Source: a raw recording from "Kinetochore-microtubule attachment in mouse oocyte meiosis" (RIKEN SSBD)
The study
The authors ask how the stability of kinetochore-microtubule attachments is regulated in space and time during meiosis I in mouse oocytes, including how it relates to stretching of bivalents (paired homologous chromosomes), to Aurora B/C kinase and to kinetochore phosphorylation.

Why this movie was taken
It is one of several recordings of oocytes with two kinetochore markers; others are labelled meiosis II. Its exact purpose is not stated. Left panel: Hec1-mEGFP (green, outer kinetochore) and tdTomato-CENP-C (magenta, inner kinetochore), a maximum projection of 17 planes 1.5 µm apart, so depth is lost. Right panel: transmitted light, middle plane only. The folder name says the first 5 h of meiosis I, but the stage at the first frame is not recorded. No drug or other treatment is stated. There are 16 frames, about 19.5 min apart, from 0 to 292.1 min; 3 are missing and black. Scale 0.060 µm per pixel in the original data, field 27 µm. Whole-field jumps are probably microscope re-centring. Images are smoothed, gamma 0.8, with fixed contrast per channel; a weak channel can show mostly background, and bleaching is uncorrected.

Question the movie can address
Where are the outer and inner kinetochore markers, and how do their positions, spacing and brightness change, if at all, over this period?

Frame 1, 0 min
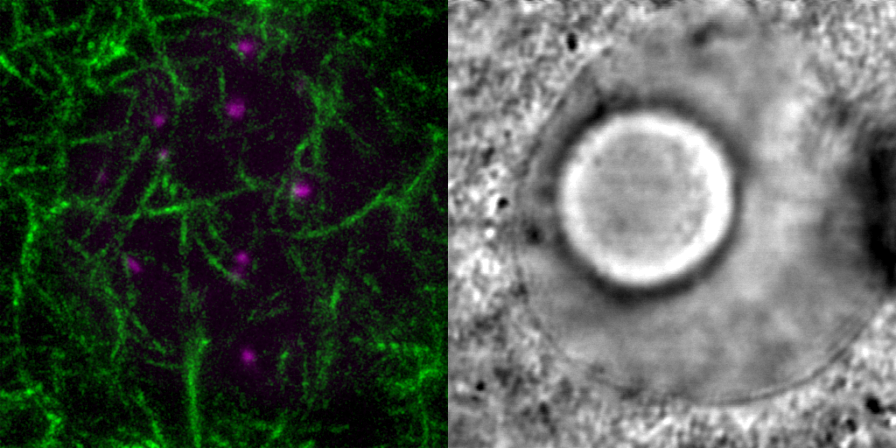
This is a mouse oocyte still in prophase I arrest or just leaving it, with its nucleus (the germinal vesicle) intact. Transmitted light shows a smooth nuclear boundary, roughly 24 µm across and partly outside the field, around one large round nucleolus, with granular cytoplasm outside.

Inside are 20 bivalents, paired homologues that a spindle must eventually pull apart. CENP-C sits on centromeric chromatin as the inner kinetochore; Hec1, part of the Ndc80 complex, is the outer layer that grips microtubules. In other work, mouse oocytes without centrioles build a spindle after nuclear envelope breakdown, and attachments stabilise only later, once it is bipolar (PMC12214816). Following both markers could show when the outer layer assembles and how bivalents are later positioned and stretched.

At present the two markers are largely in different compartments. CENP-C is nuclear: about eleven spots, far fewer than the 40 homologous centromere regions, so centromeres are probably clustered, plus a faint pool throughout the nucleoplasm that stops sharply at the nuclear edge. This pool is probably expressed CENP-C not bound at centromeres. Hec1 instead lights up a filament network, densest in the cytoplasm. Those filaments are probably interphase microtubules bound by expressed Hec1; the ones crossing the nucleus likely lie above or below it in this projection. Most CENP-C spots lack clear matching Hec1, so outer kinetochores do not appear assembled yet.

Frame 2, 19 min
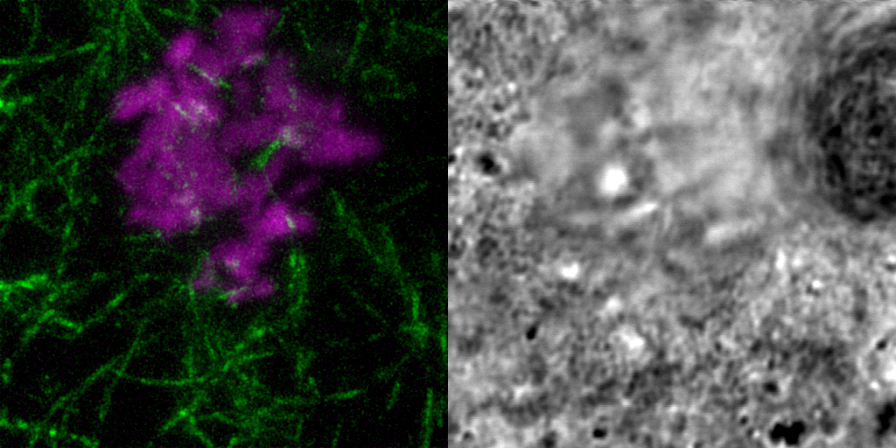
The oocyte has broken down its nuclear envelope and entered meiosis I. Within one 19-min interval the smooth nuclear boundary and large nucleolus have gone, leaving a pale, ill-defined zone beside granular cytoplasm. In other work, Cdk1 activation drives this envelope and nucleolar disassembly along with chromosome condensation.

CENP-C no longer marks only a few spots above a diffuse nuclear pool. It coats a lobed mass about 15-17 µm across, whose projections look like condensed, crowded bivalents, while the space around them is now nearly free of it. Because the CENP-C pool was already inside the nucleus, new access to chromatin is not needed to explain this. The pool probably bound along the condensing arms, while any unbound remainder diluted into the cytoplasm. The broad coat could hide true inner kinetochores.

Hec1 now reaches the chromosomes as small patches and short streaks within the mass, perhaps the first outer kinetochore loading, though microtubules overlapping in projection could look the same. Most Hec1 still lies on scattered cytoplasmic filaments, which are sparser than before breakdown. No bipolar spindle is visible, so these frames give no evidence of bivalent stretching or stable attachment yet.

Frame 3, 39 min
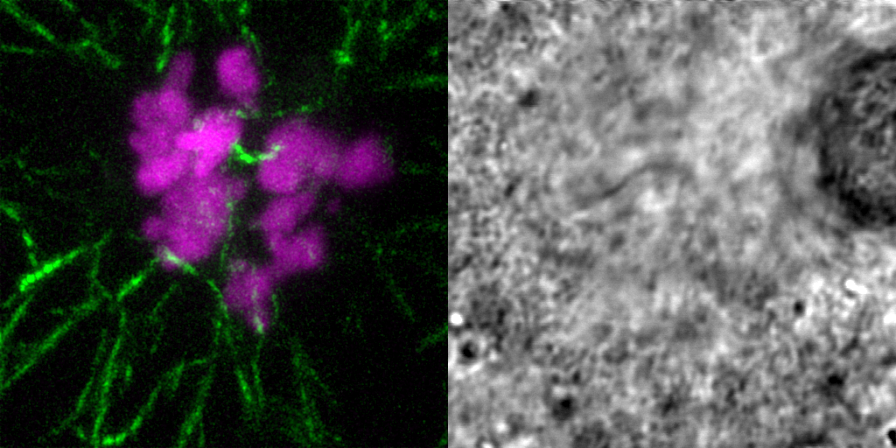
The bivalents are condensing further and separating from one another. The ragged mass has resolved into smooth, rounded lobes with clear gaps, though its overall width has barely changed, so this is compaction of individual chromosomes rather than gathering by a spindle. CENP-C still coats whole lobes and has brightened across nearly all of them, by about 70% on average, while the area they cover has shrunk by about a fifth. Compaction, overlap in projection or continued loading could each explain that, and inner kinetochores remain hidden.

Hec1-marked filaments have become fewer, longer and thicker, and many on one side now point toward the chromosomes. This suggests that the cytoplasmic microtubules are being bundled and reorganised around the bivalents, possibly helped by the expressed Hec1 itself. One bright, bent bundle spans a gap between two chromosome groups and overlaps the edge of one, while another filament ends against the mass. These are contacts in projection, not proven kinetochore attachments.

Hec1 has not formed paired spots on the bivalents; only faint patches lie there, so outer kinetochore assembly is still unclear. No bipolar spindle is visible.

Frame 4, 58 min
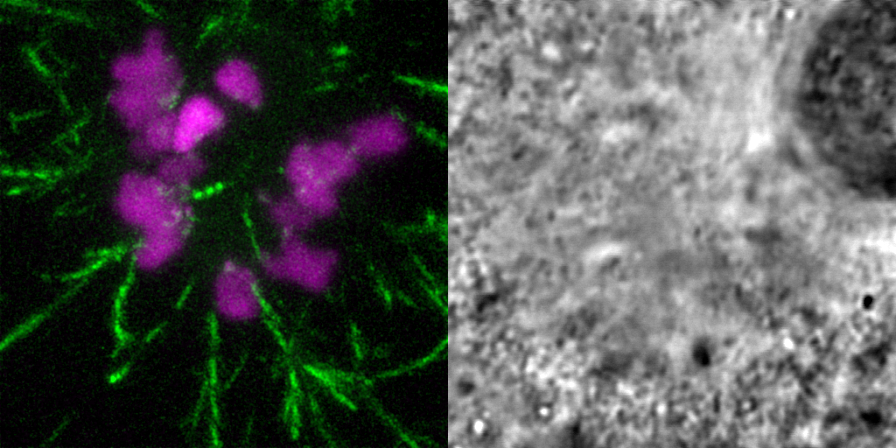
The bivalents are spreading outward, leaving an open centre: the crowded mass has become a broken ring of separate lobes around a chromosome-poor space about 5 µm wide. The gap between the two main groups has widened, while the overall spread has grown only slightly. In other work, mouse oocyte bivalents move onto the surface of a central microtubule ball before congressing. This could be that step, but the centre shows only faint Hec1 haze and a few short filaments, so a dense ball is not demonstrated. Hec1 may label only some microtubules.

The bent bundle between groups is gone; a short row of three Hec1 beads lies nearby, perhaps its remnant. Small Hec1 patches are now clearer along several inward-facing chromosome edges, consistent with early outer kinetochore loading or contact with fine microtubules. They remain far weaker than the outer filaments, several of which still converge on the chromosomes.

CENP-C still coats whole lobes, so paired inner kinetochores, and hence stretching, cannot be judged.

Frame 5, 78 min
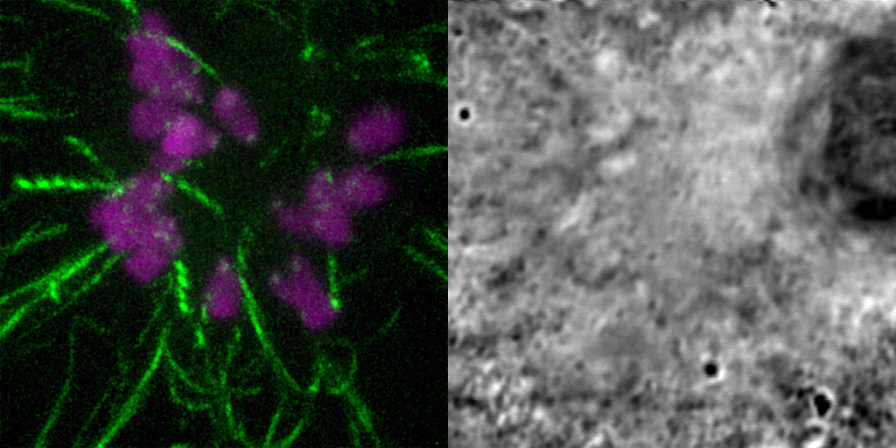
The bivalents remain in an open ring and are probably beginning to orient their centromeric ends inward. The gap between the two main groups has widened slightly, to about 6 µm, and one bivalent has separated clearly from its neighbours. Small Hec1 spots now sit at discrete tips: the lone lower bivalent carries one at its narrow inward end, and its neighbour has two on inward-facing projections. This strengthens the case for outer kinetochore assembly, since mouse centromeres lie near chromosome ends. In other work, early mouse oocyte bivalents form a belt with kinetochores facing inward, but the centre here still shows no dense microtubule ball.

Hec1-decorated filaments outside are longer and more curved, and a roughly 4 µm filament now extends from one group into the centre. None is a proven attachment.

CENP-C has dimmed on nearly every lobe, so bleaching or loss from the arms could explain it. It still coats them, leaving inner kinetochore pairs and stretching unmeasurable.

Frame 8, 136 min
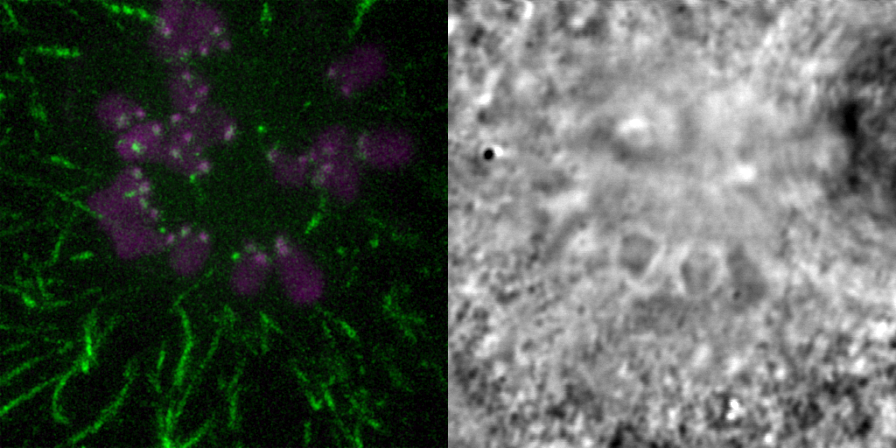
The oocyte has assembled recognisable kinetochores. CENP-C spots were already emerging at inward bivalent tips at 97 min, and by 136 min they stand out compactly, most with Hec1 touching or overlapping them. Over the 58 min since 78 min the CENP-C coat on the arms halved while the tips stayed about as bright, and Hec1 at these sites roughly doubled. Bleaching alone would not explain such a difference, so CENP-C is probably being lost from the arms or enriched at centromeres as the outer layer loads.

Most outlying kinetochores face the ring's open centre, strengthening the inward-orientation idea. Several bivalents carry two spots about 1.2 µm apart at the same inward end. These may be homologous kinetochores not yet pulled to opposite sides, so the bivalents appear little stretched.

The ring keeps its overall width around a smooth, granule-poor zone with faint Hec1 haze. An early spindle might occupy it, but no poles or fibres are resolved. Cytoplasmic Hec1 filaments had gathered into parallel bundles and hooped loops at 97 min, one running along the ring's edge. By 136 min those loops are gone and the filaments are shorter; disassembly, Hec1 leaving them or bundles moving out of view would each fit.

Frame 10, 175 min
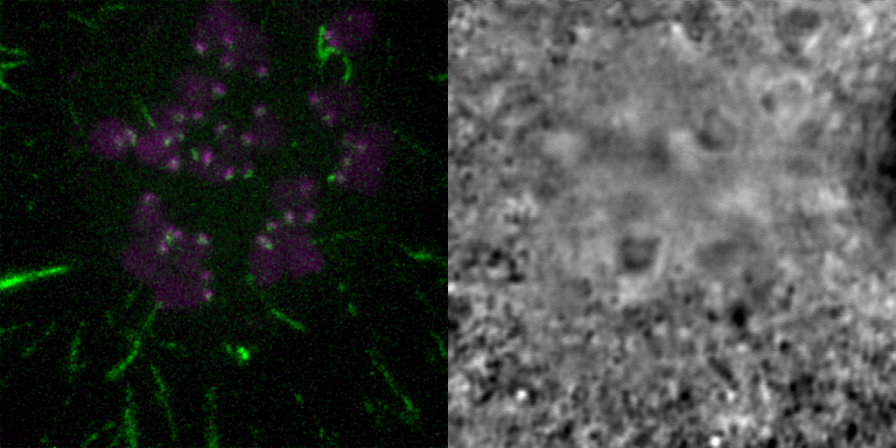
The bivalents are rearranging within the spindle region but have not yet aligned. The open ring has broken: by 156 min a row of bivalents lay across the formerly empty centre, and now several sit in its upper part, while the overall spread remains about 18 µm. Microtubule forces probably carry them, but tilting of the whole array, or bivalents sliding over a rounded spindle's near or far face, would look similar in projection.

CENP-C and Hec1 now coincide as small, discrete spots on most bivalents, supporting established two-layer kinetochores. Lower bivalents still face the remaining gap, but some central ones carry spots spaced about 1.8 µm apart on different sides. This may be early stretching towards opposite poles, although pairing and depth are uncertain.

Hec1-marked cytoplasmic filaments have thinned out further, with one hooked filament beside an outlying bivalent. The smooth, granule-poor zone persists, but neither poles nor a metaphase plate are visible, so stable attachment remains unproven.

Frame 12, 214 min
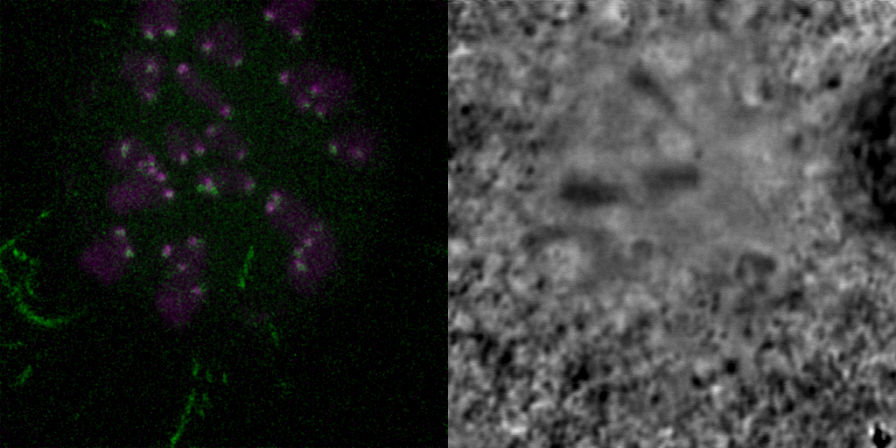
At least some bivalents now appear stretched, with their homologous kinetochores probably pulled in opposite directions. The clearest is a thin rod with CENP-C spots at its two ends about 3.6 µm apart, twice the widest spacing noted at 175 min; it was not evident at 195 min. Two central neighbours have spots about 2.4 µm apart. Transmitted light independently shows three dark rods in the middle plane. Two match stretched bivalents, the thin rod and one neighbour, so those shapes are not just projection overlap. The third is a bivalent whose kinetochores lie at one end only, so a rod-like chromosome is not by itself proof of opposing pulls.

Stretching implies opposing pulls, so microtubule attachment is now likely, though its stability is untested. The likely pairs point in different directions, and several outer bivalents still carry both spots on their inward side. The oocyte therefore has a mixed population, without a metaphase plate or common axis.

Hec1 remains at kinetochores as bright as at 136 min, and its faint haze fills the granule-poor chromosome region, as a developing spindle might. Cytoplasmic filaments are fewer and dimmer. Bleaching alone is unlikely, since kinetochore Hec1 has not faded; microtubule loss, Hec1 release or filaments leaving the field would fit.

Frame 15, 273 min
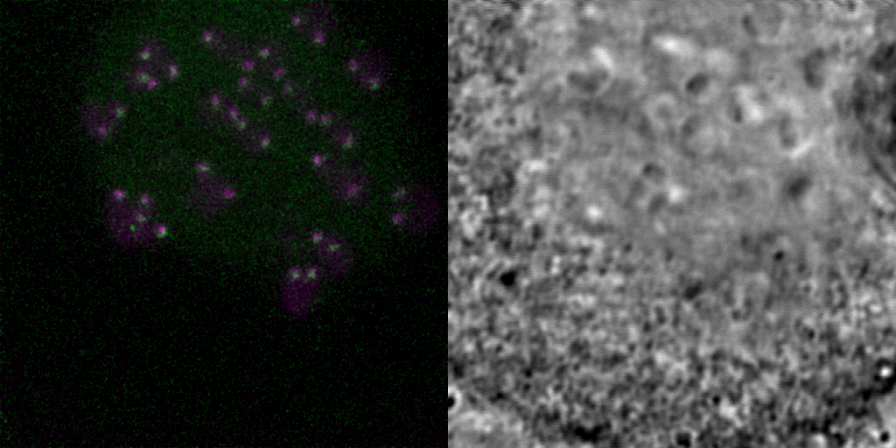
Biorientation has probably spread among the central bivalents, and their pulls now share a direction. About nine likely CENP-C pairs there lie close to one diagonal, unlike the differently angled rods at 214 min, as expected if they feel the two sides of one spindle axis. Their typical spacing is about 2.0 µm, up from about 1.3 µm, so more bivalents are stretched, although the widest, 2.8-3.0 µm, stay below the earlier 3.6 µm. Crowding makes pairing uncertain, and the 59-min gap hides individual paths.

Outer bivalents lag: several still carry both kinetochores on their inward side, the lowest only about 1 µm apart. In other work, bivalents moving to the inner spindle equator also stretch earlier than those left outside (PMC12457643). The array remains roughly 20 µm across with no metaphase plate.

Hec1 haze still fills a sharply bounded domain matching the granule-poor zone, as it did at 214 min, now slightly brighter, with bivalents within it and around its edge. This fits a broad spindle; in meiosis II oocytes with the same markers similar haze outlines a barrel-shaped spindle. Soluble Hec1 enriched here would look similar, and no poles are resolved. Bright cytoplasmic Hec1 filaments are gone from this view, perhaps through disassembly, Hec1 release or a changed focal position. Hec1 still accompanies most CENP-C spots, so kinetochores remain two-layered.

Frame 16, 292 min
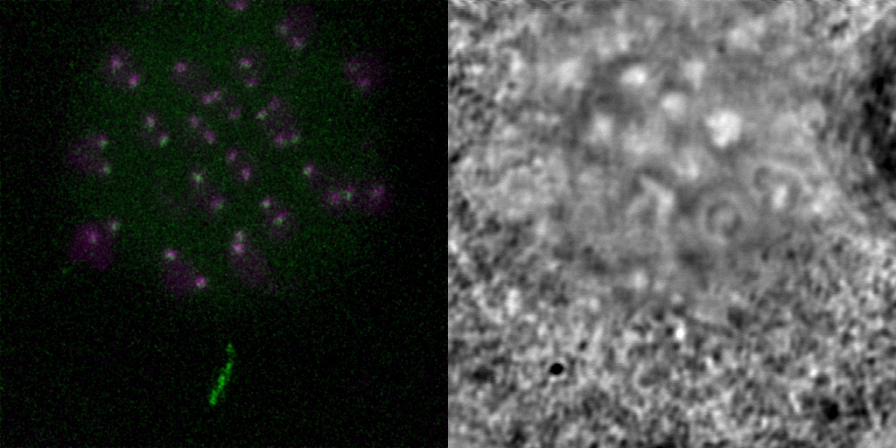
The bivalents have spread into the gap of the spindle region, and their kinetochore pairs now appear closer together. Likely central pairs are typically about 1.3 µm apart, down from about 2.0 µm at 273 min, and the widest is about 2.5 µm. They still favour the same diagonal, but less uniformly than 19 min ago. Tension may have relaxed, but bivalents tilting out of the plane would shorten the projected spacing equally. Transmitted light favours some tilt: several chromosomes in its middle plane are rounded profiles rather than rods, as if seen partly end-on. A tilted plate could look like this broad disc, so metaphase alignment is neither shown nor excluded.

Outer bivalents still lag, some holding both kinetochores on their inward side, although one at the lower edge has spots about 2.5 µm apart at its two ends. Hec1 still accompanies most CENP-C spots. Its haze again fills the region, now with a nearly circular outline and no resolved poles; a spherical spindle, or a bipolar one seen obliquely, would fit.

A bright Hec1 rod, about 4 µm long, lies in the cytoplasm clear of the bivalents. Hec1 filaments therefore had not permanently disappeared at 273 min; one either reformed or moved into view.

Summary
To separate homologous chromosomes, an oocyte must load outer kinetochores onto inner ones, attach them to microtubules and pull each bivalent both ways. At 0 min the germinal vesicle was intact, with CENP-C in about eleven spots and a diffuse nuclear pool, and Hec1 on cytoplasmic filaments, probably microtubules. By 19 min the envelope and nucleolus had gone, and CENP-C coated the crowded chromosomes. Bivalents became distinct lobes by 39 min and formed an open ring from 58 min. Small Hec1 spots appeared at inward-facing tips by 78 min, with CENP-C spots emerging there at 97 min. By 136 min two-layer kinetochores had clearly assembled, the outlying ones mostly facing the ring's centre. Bivalents entered that centre by 156-175 min. At 214 min some were stretched, which implies opposing pulls, while outer ones still held both kinetochores inward. At 273 min the central pairs shared a direction; by 292 min they were less uniform and appeared closer together. Neither spindle poles nor a metaphase plate was clear.

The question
Partly answered. CENP-C moved from nuclear spots and nucleoplasm (0 min) to whole chromosomes (19-78 min), then stood out at centromeric tips (clearly from 136 min). Hec1 was mainly filamentous at first, rose at the tips between 78 and 136 min, then stayed about equally bright there and accompanied most CENP-C spots. Apparent homologous pairs were typically 1.2 µm apart at 136 and 175 min. One reached 3.6 µm at 214 min, but typical central pairs went from about 1.3 µm (214 min) to 2.0 µm (273 min) and 1.3 µm (292 min). Arm CENP-C fell about fourfold from 78 min while tips lost only about a quarter, and Hec1 filaments vanished while kinetochore Hec1 held steady, so uncorrected bleaching does not explain either alone. Projection hides depth, pairing is uncertain and three frames are missing. The distance between Hec1 and CENP-C within one kinetochore was not measured, and attachment stability was not tested.

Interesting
First, CENP-C transiently coated chromosome arms after envelope breakdown (19-78 min), then faded there more than at centromeres; two other oocytes did the same. The nucleoplasmic pool of expressed protein may bind condensing chromatin before centromeres retain it. The pattern is clear; the cause is uncertain. Antibody staining of uninjected oocytes, lower expression and photobleaching recovery would test it.

Second, Hec1 decorated cytoplasmic filaments that thickened by 39 min and formed loops at 97 min, then largely vanished, although one rod remained at 292 min. Filaments also dwindled in two other oocytes. Expressed Hec1 may bind and bundle microtubules until they disassemble or its affinity falls, perhaps through phosphorylation. I am fairly confident these are microtubules, but not why they were lost. An independent microtubule marker, nocodazole and Hec1 phosphosite mutants would help.

Third, central bivalents stretched while several outer ones kept both kinetochores inward (214-292 min). Other work reports that bivalents at the inner spindle equator stretch earlier than outer ones (PMC12457643), so position may influence when biorientation occurs. Confidence is moderate, as tilt affects spacing. Three-dimensional tracking at shorter intervals with cold-stable microtubule assays could test this.

